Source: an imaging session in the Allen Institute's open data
# Inhibition in the visual cortex of a mouse that keeps settling back to rest

This mouse was supposed to be learning to lick when a striped pattern changed. For much of the hour it sat still and let the changes pass. After every ten misses in a row the apparatus gave it a free drop of water. The mouse stirred, drank, fidgeted for some twenty seconds and settled again. That happened 24 times, about every two minutes.

The repetition shows how cortical inhibition moves between rest and activity. Deep inhibitory cells responded at once, cells above them built up over several seconds, and a group near the surface turned down. That last group was only halfway back twelve seconds after the animal had stopped moving. Through all of this the same population carried an almost faultless record of the pattern on the screen, even when the mouse was not responding to it.

## The cells and the task

Inhibitory neurons are a minority in cortex, and other work has shown that they divide their labour. Parvalbumin cells inhibit the cell bodies of excitatory neurons, and somatostatin cells inhibit their dendrites. VIP cells mainly inhibit other inhibitory cells. Neurogliaform cells, common near the surface, spread a slow, diffuse inhibition.

Here inhibitory cells of all kinds carried the calcium indicator jGCaMP8s, in a four-month-old, water-restricted female. Eight planes of primary visual cortex were imaged about eleven times a second. They were 400 µm wide and 32 to 304 µm deep, spanning roughly layers 1 to 3. They held 760 cells, after discounting 59 probably seen twice. Activity is given as the percentage rise in fluorescence over baseline (ΔF/F), and differences in percentage points. Molecular types were not available, so every type named below is a guess.

In this early stage of training a stationary grating stays on the screen and occasionally turns by 90° (Garrett et al., 2020, eLife). Here it took four positions and changed 324 times, typically every nine seconds. The first five changes also brought free water. The logged change times ran one second late against both water delivery and the neural response, and have been shifted accordingly.

The mouse earned water on 26 of the 295 changes that brought no free drop, about twice what its background licking would have won. When it had not licked for 20 seconds, it caught one change in 153. Yet it was responsive, moving a median 0.17 s after a free drop. It hardly ever ran, so movement below means licking and shuffling on the wheel.

## Inhibitory cells form overlapping teams ordered by depth

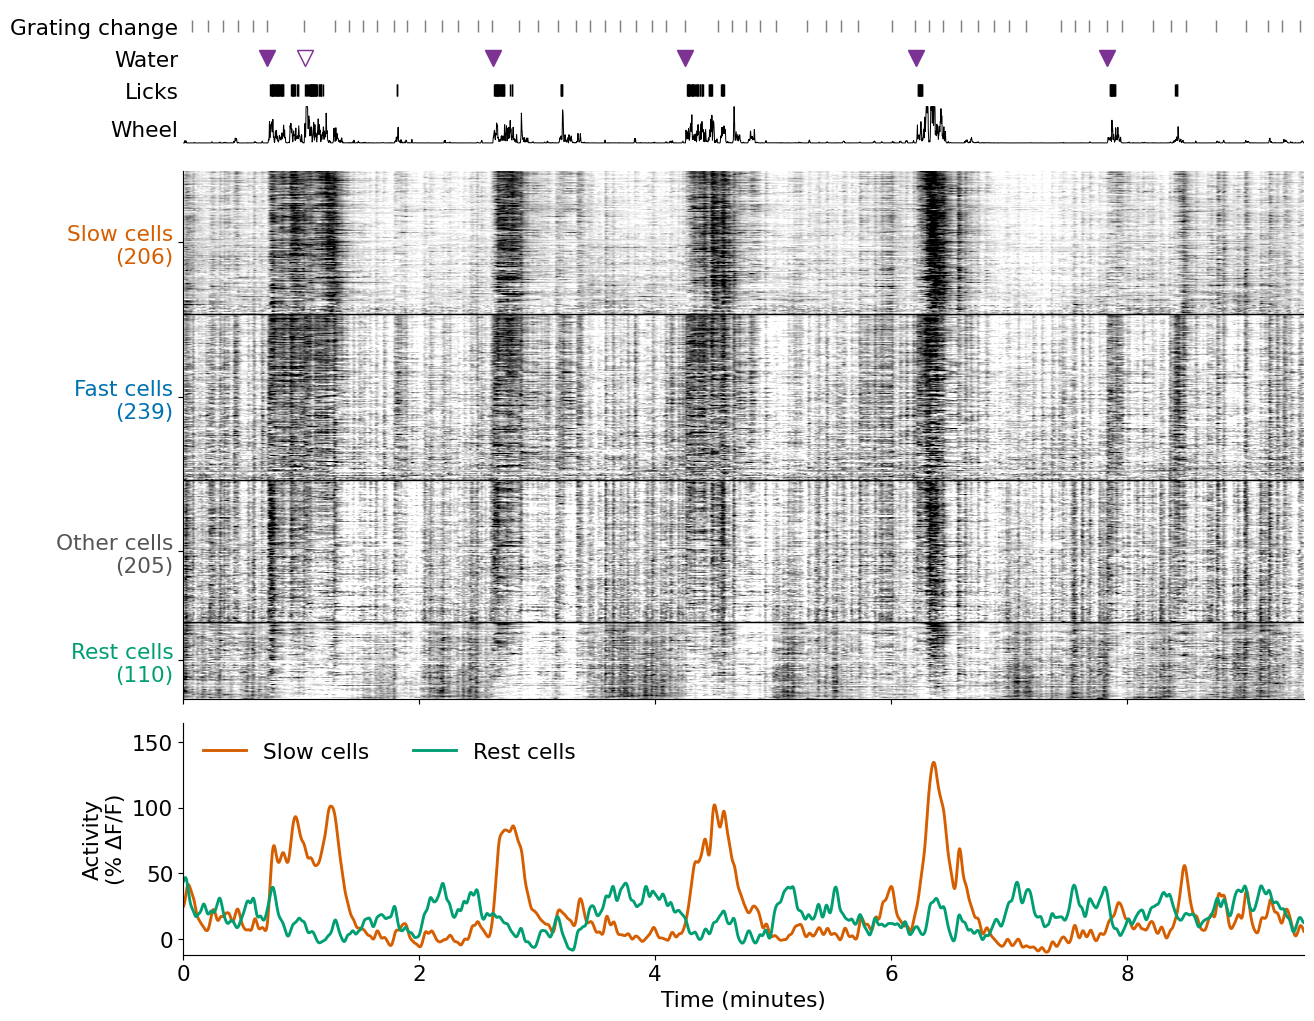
The figure shows five cycles of rest and activity. Each row is a cell, darker when more active. Filled triangles are free drops, and the open one was earned.

Movement raised activity in 586 cells (77%) and lowered it in 85 (11%), compared with stillness lasting over ten seconds. Each cell kept its habit through the hour: the effects in the two halves correlated at 0.93. The average pair of cells correlated at 0.24, and one shared pattern accounted for 29% of the variance.

Cells that fluctuated together can be sorted into four broad groups, named here for their behaviour. The 239 **fast cells** lay mostly deep and made up 67% of the cells at 228 µm. The 206 **slow cells** lay mostly above them and made up 53% at 150 µm. The 110 **rest cells** made up 37% of the top two planes but only 4% from 193 µm down. The other 205 cells were scattered in depth and followed movement weakly. The groups grade into one another, but 81% of cells fell into the same group in each half hour, against 27% by chance.

Membership mattered much more than distance. Two slow cells over 300 µm apart correlated at 0.50, whereas a slow cell and a rest cell within 60 µm of each other correlated at only about 0.1. Shared background light or tissue movement would tend to make neighbours alike. The likelier explanation is that widely distributed inputs reach the whole patch, and each kind of cell reads them through its own receptors and connections.

## Fast cells respond at once and slow cells take seconds

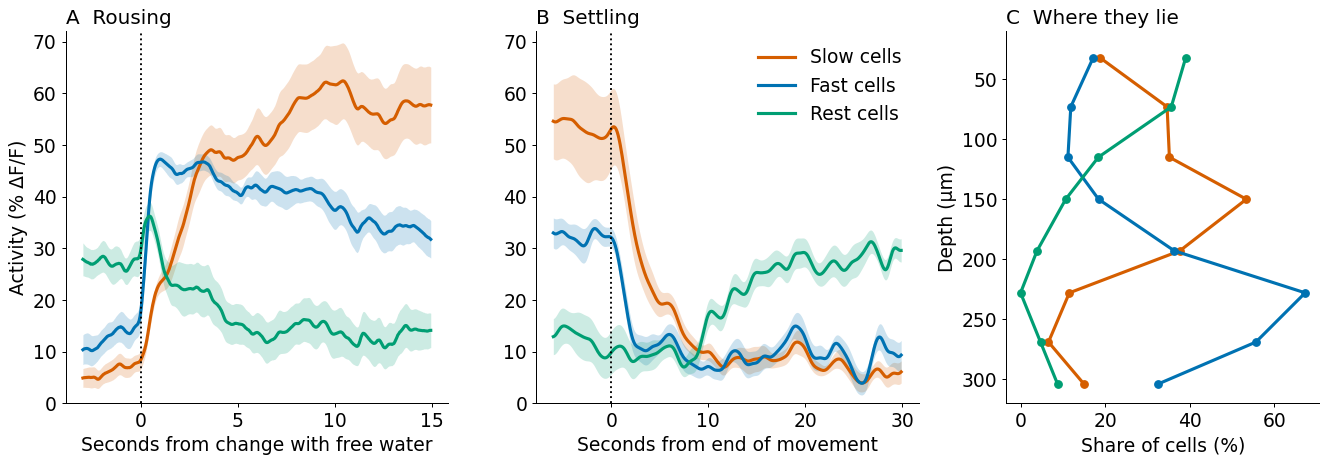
Twenty of the free drops, each paired with a grating change, found the mouse at rest. Fast cells reached half their peak in 0.3 s and peaked at one second. Slow cells needed about 2.3 s to get halfway, and they rose on all twenty occasions. On a typical one they levelled off by four seconds, about 44 points up. Their average crept on to 56 points at ten seconds, largely because of a few bouts in which the whole population surged. When movement ended, fast cells fell halfway in 1.4 s and slow cells in 2.8 s. Shading in the figures shows standard errors.

Part of the fast cells' head start is visual. A grating change alone raised them by 9 points and the slow cells by only 1. When the mouse moved of its own accord, the two groups began rising at nearly the same time, but the slow cells took about a second longer to get halfway.

Water was not required. In twenty unrewarded bouts the slow cells rose 18 points within the first four seconds, against 36 after a free drop with similar wheel movement. The extra could reflect reward, more licking or stronger arousal.

The slow cells' depth, strong link to movement and weak response to gratings suggest VIP cells. In other work, VIP cells across the cortex respond to reinforcement (Szadai et al., 2022, eLife). In visual cortex they favour weak stimuli, while somatostatin cells favour strong ones (Millman et al., 2020, eLife). The fast cells probably mix somatostatin and parvalbumin cells. A plausible mechanism is direct excitation from the local network for fast cells and a gradual build-up of acetylcholine for slow cells, although slower calcium clearance could also contribute.

If the slow cells are VIP cells, they did not silence the deeper inhibitory population, because both stayed high together. Joint activation of this kind has also been seen in mice running during visual stimulation (Pakan et al., 2016, eLife).

## Rest cells return only after a delay

The rest cells answered a grating change with free water by a brief rise, then fell about 13 points. Stillness did not bring them straight back. Three to eight seconds after a bout they remained at 9% ΔF/F, and by 20 to 30 seconds they had reached 28%. They rose after all 17 bouts that were followed by a long enough pause, passing halfway at about 12 s on average and at 8 to 19 s on single occasions. The delay showed no link to how long ago the last water had arrived.

This leaves a gap in the cycle. For several seconds after movement the fast cells have dropped, the slow cells are fading and the rest cells have not yet returned. A mouse that has been still for five seconds therefore has a different mix of cortical inhibition from one that has been still for twenty, though the wheel is equally quiet.

The delayed return belongs to the cells themselves. Their uncorrected fluorescence rose 8.5%, while the surrounding mesh of axons and dendrites, the neuropil, rose 2.4%. The number of cells suppressed during movement is less certain, because the neuropil brightens then. With no allowance for its light, 29 cells were suppressed, all within 150 µm of the surface. With full subtraction, 115 were.

Bugeon et al. (2022, Nature) found that certain putative neurogliaform and layer 1 VIP subtypes, like parvalbumin basket cells, are most active in quiet, synchronised states. They also linked a preference for such states to inhibitory acetylcholine receptors. Cholinergic axons wind down slowly after locomotion (Reimer et al., 2016, Nature Communications). A reasonable guess is that lingering acetylcholine holds the rest cells down. Inhibition from the slow cells is another candidate, since the rest cells recover just as the slow cells finish fading.

One observation does not fit a simple seesaw. In eleven brief surges, totalling 40 seconds and mostly during movement, mean activity across the population exceeded 60% ΔF/F. The rest cells joined in and reached 50%, well above their resting level. Whatever restrains them can be overridden, and the cause of these surges is unknown.

## The record of a motionless grating persists

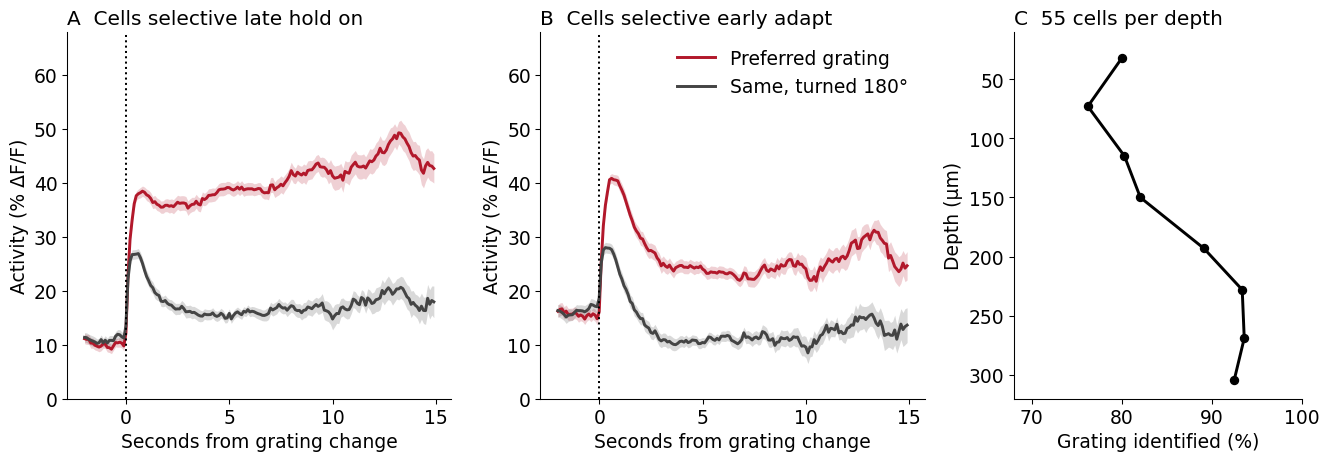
Responses to an unchanging image are usually expected to adapt, and the average response here was indeed brief. Yet between 4 and 6.5 s after a change, 525 cells (69%) still distinguished the four gratings. Most did so weakly, but in 61 the grating explained over a quarter of the variation between presentations. Of those 61, 51 lay in the deepest three planes.

The hundred cells most selective at that late stage, chosen on separate trials, showed no decline during long presentations. They stood at 36% ΔF/F one to two seconds into their preferred grating, and at 46% after 12 to 15 seconds. They also held up when the mouse was still. Other cells did adapt. The hundred most selective just after a change, only 39 of them the same cells, fell from a peak of 41% to 24% within five seconds, though they kept a preference.

One second of population activity, taken after the initial response, identified the grating 98.8% of the time in held-out parts of the session. Chance is 25%. All 308 samples taken more than 15 s after a change, from about forty presentations, were correct. Accuracy was 98.8% during movement and 99.8% in prolonged stillness. A readout built only on movement periods scored about 90% in prolonged stillness, so the changes of state largely preserve the visual pattern. Sets of 55 cells scored 92–94% in the deepest three planes and 76–80% in the top two.

The cells signalled more than orientation. A grating turned by 180° has the same orientation and should differ only in where its light and dark bars fall. Yet the late-selective cells sank to 17% ΔF/F for this twin of their preferred grating. In all, 352 cells distinguished the twins at one orientation and 158 at the other. For the first pair, preference shifted across the field, weakly among cell bodies and clearly in the neuropil.

The probable cause is the map of visual space. A patch of cortex this small views a limited part of the screen, so it matters whether an edge, a light bar or a dark bar sits there. Inhibitory cells pooling local excitation would inherit that bias. The neuropil alone identified the grating 97% of the time, which fits, although the cell bodies lost almost no accuracy when its light was fully subtracted. Small eye movements may keep refreshing the input, but gaze data were not available.

## Unanswered changes still reach the cortex

Across 138 changes that the mouse sat through without moving, 430 cells (57%) were excited and 42 (6%) were suppressed. Mean activity peaked 8 points up at 0.3 s and was back at baseline by about 1.4 s. Excitation reached 75–86% of cells in the deepest three planes and about a third to a half in those above. A signal ascending from layer 4 could explain this, as could the mix of cell types, since the share was lowest at 150 µm, where slow cells dominate. The response did not weaken over the hour.

In single cells it was faint. A typical change lifted only 7% of cells beyond their own ordinary fluctuations, against 2% at a typical moment without one. Just eight cells stood out on most trials, and the most responsive tenth supplied 38% of the total. Together, however, the cells were unambiguous. In held-out parts of the session, their pattern in the first half second revealed every change that found the mouse still, with 1% false alarms.

In the first 0.3 s the population rose 9.3 points on changes that earned water. It rose 7.5 points on changes missed during prolonged stillness, which is not a reliable difference. Misses soon after licking gave a reliably smaller 6.6 points. However, the mouse was already starting to move on successful trials, and allowing for that left the advantage uncertain. Changes evidently arrived in this cortex whether or not the animal answered. Its failures more probably lay in motivation, or in a link from seeing to licking that was still weak.

## At rest, the upper layers pulse together

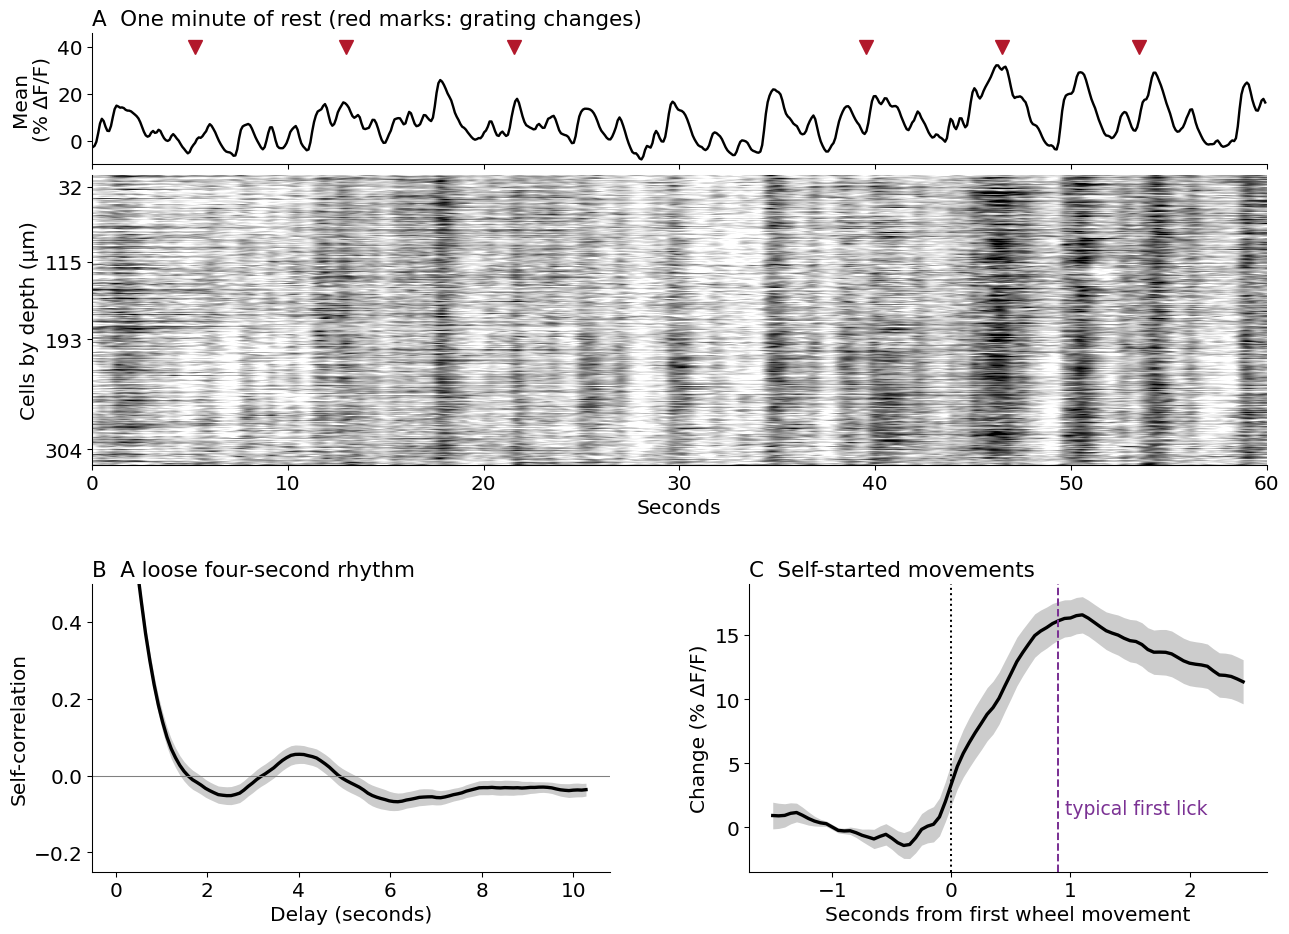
During about half an hour of rest, the population rose and fell together some 14 times a minute, or 8 to 18 with stricter or looser criteria. These pulses, the crests of a continuous fluctuation, lasted about 1.2 s and came a median 3.7 s apart. They vanished when the cells' traces were shifted against each other in time. The rhythm was loose, with a self-correlation of only 0.06 at four seconds, but it appeared both early and late in the session and did not depend on the grating changes.

The 289 pulses that fell well away from any change averaged 15 points. They were picked out by their size, but they show that the resting cortex routinely produces events larger than its average response to the task's cue.

Pulses were also more evenly shared than visual responses. On average 733 of the 760 cells rose, including the rest cells, and the strongest tenth supplied only 20% of the total. A single pulse lifted a median 14% of cells beyond their ordinary fluctuations. The cells favoured by pulses were largely different from those favoured by grating changes, the two patterns correlating at just 0.19. From second to second the top and bottom planes rose and fell together, correlating at 0.81.

Neuropil light does not explain this, since 661 cells still rose after its full subtraction. Body movement is part of the story. A tiny wheel twitch accompanied 24% of pulses, against 3% of the lulls between them. Yet pulses with no appreciable wheel movement were nearly as large as those with a twitch, 13 points against 17.

The pulses may be brief arousals, too weak to become action. In quiet mice, quick pupil dilations follow bursts in noradrenergic axons (Reimer et al., 2016). If that is their source, brief and sustained arousal act differently on the rest cells, exciting them in one case and holding them down in the other. Without measurements of the pupil and face, this remains a guess.

## Activity leads the tongue but barely leads the body

Before 58 spontaneous bouts of licking, the inhibitory population seemed to anticipate the act. It was halfway to its peak 0.3 s before the first lick, and about four-fifths of the way at contact.

The wheel shows that the mouse had usually begun shifting its body by then. In 54 self-started movements timed from the faintest wheel motion (panel C above), activity 0.1 to 0.3 s beforehand was not reliably above baseline. The climb began only a tenth or two of a second before the wheel stirred, although it led the first clear turn by about half a second. When licking followed, the tongue typically arrived 0.5 to 0.9 s after movement began, depending on how the start is defined.

These cells therefore showed no long preparatory ramp. They may receive a general signal of arousal or action, issued at about the same time as the command to the muscles. Timed against licks alone, that signal could easily be mistaken for a decision.

## What one session can say

These are correlations from one patch of cortex in one mouse. Calcium blurs the timing of spikes, and excitatory cells were not seen, so the effect of this inhibition on its targets is unknown. The session does show two things coexisting in the same inhibitory population: a steady record of the screen, and a depth-ordered record of how recently the animal was active. The most direct test of the interpretation would be to identify the cells. It predicts that slow cells are mostly VIP cells, and that rest cells belong to superficial subtypes rich in inhibitory acetylcholine receptors.

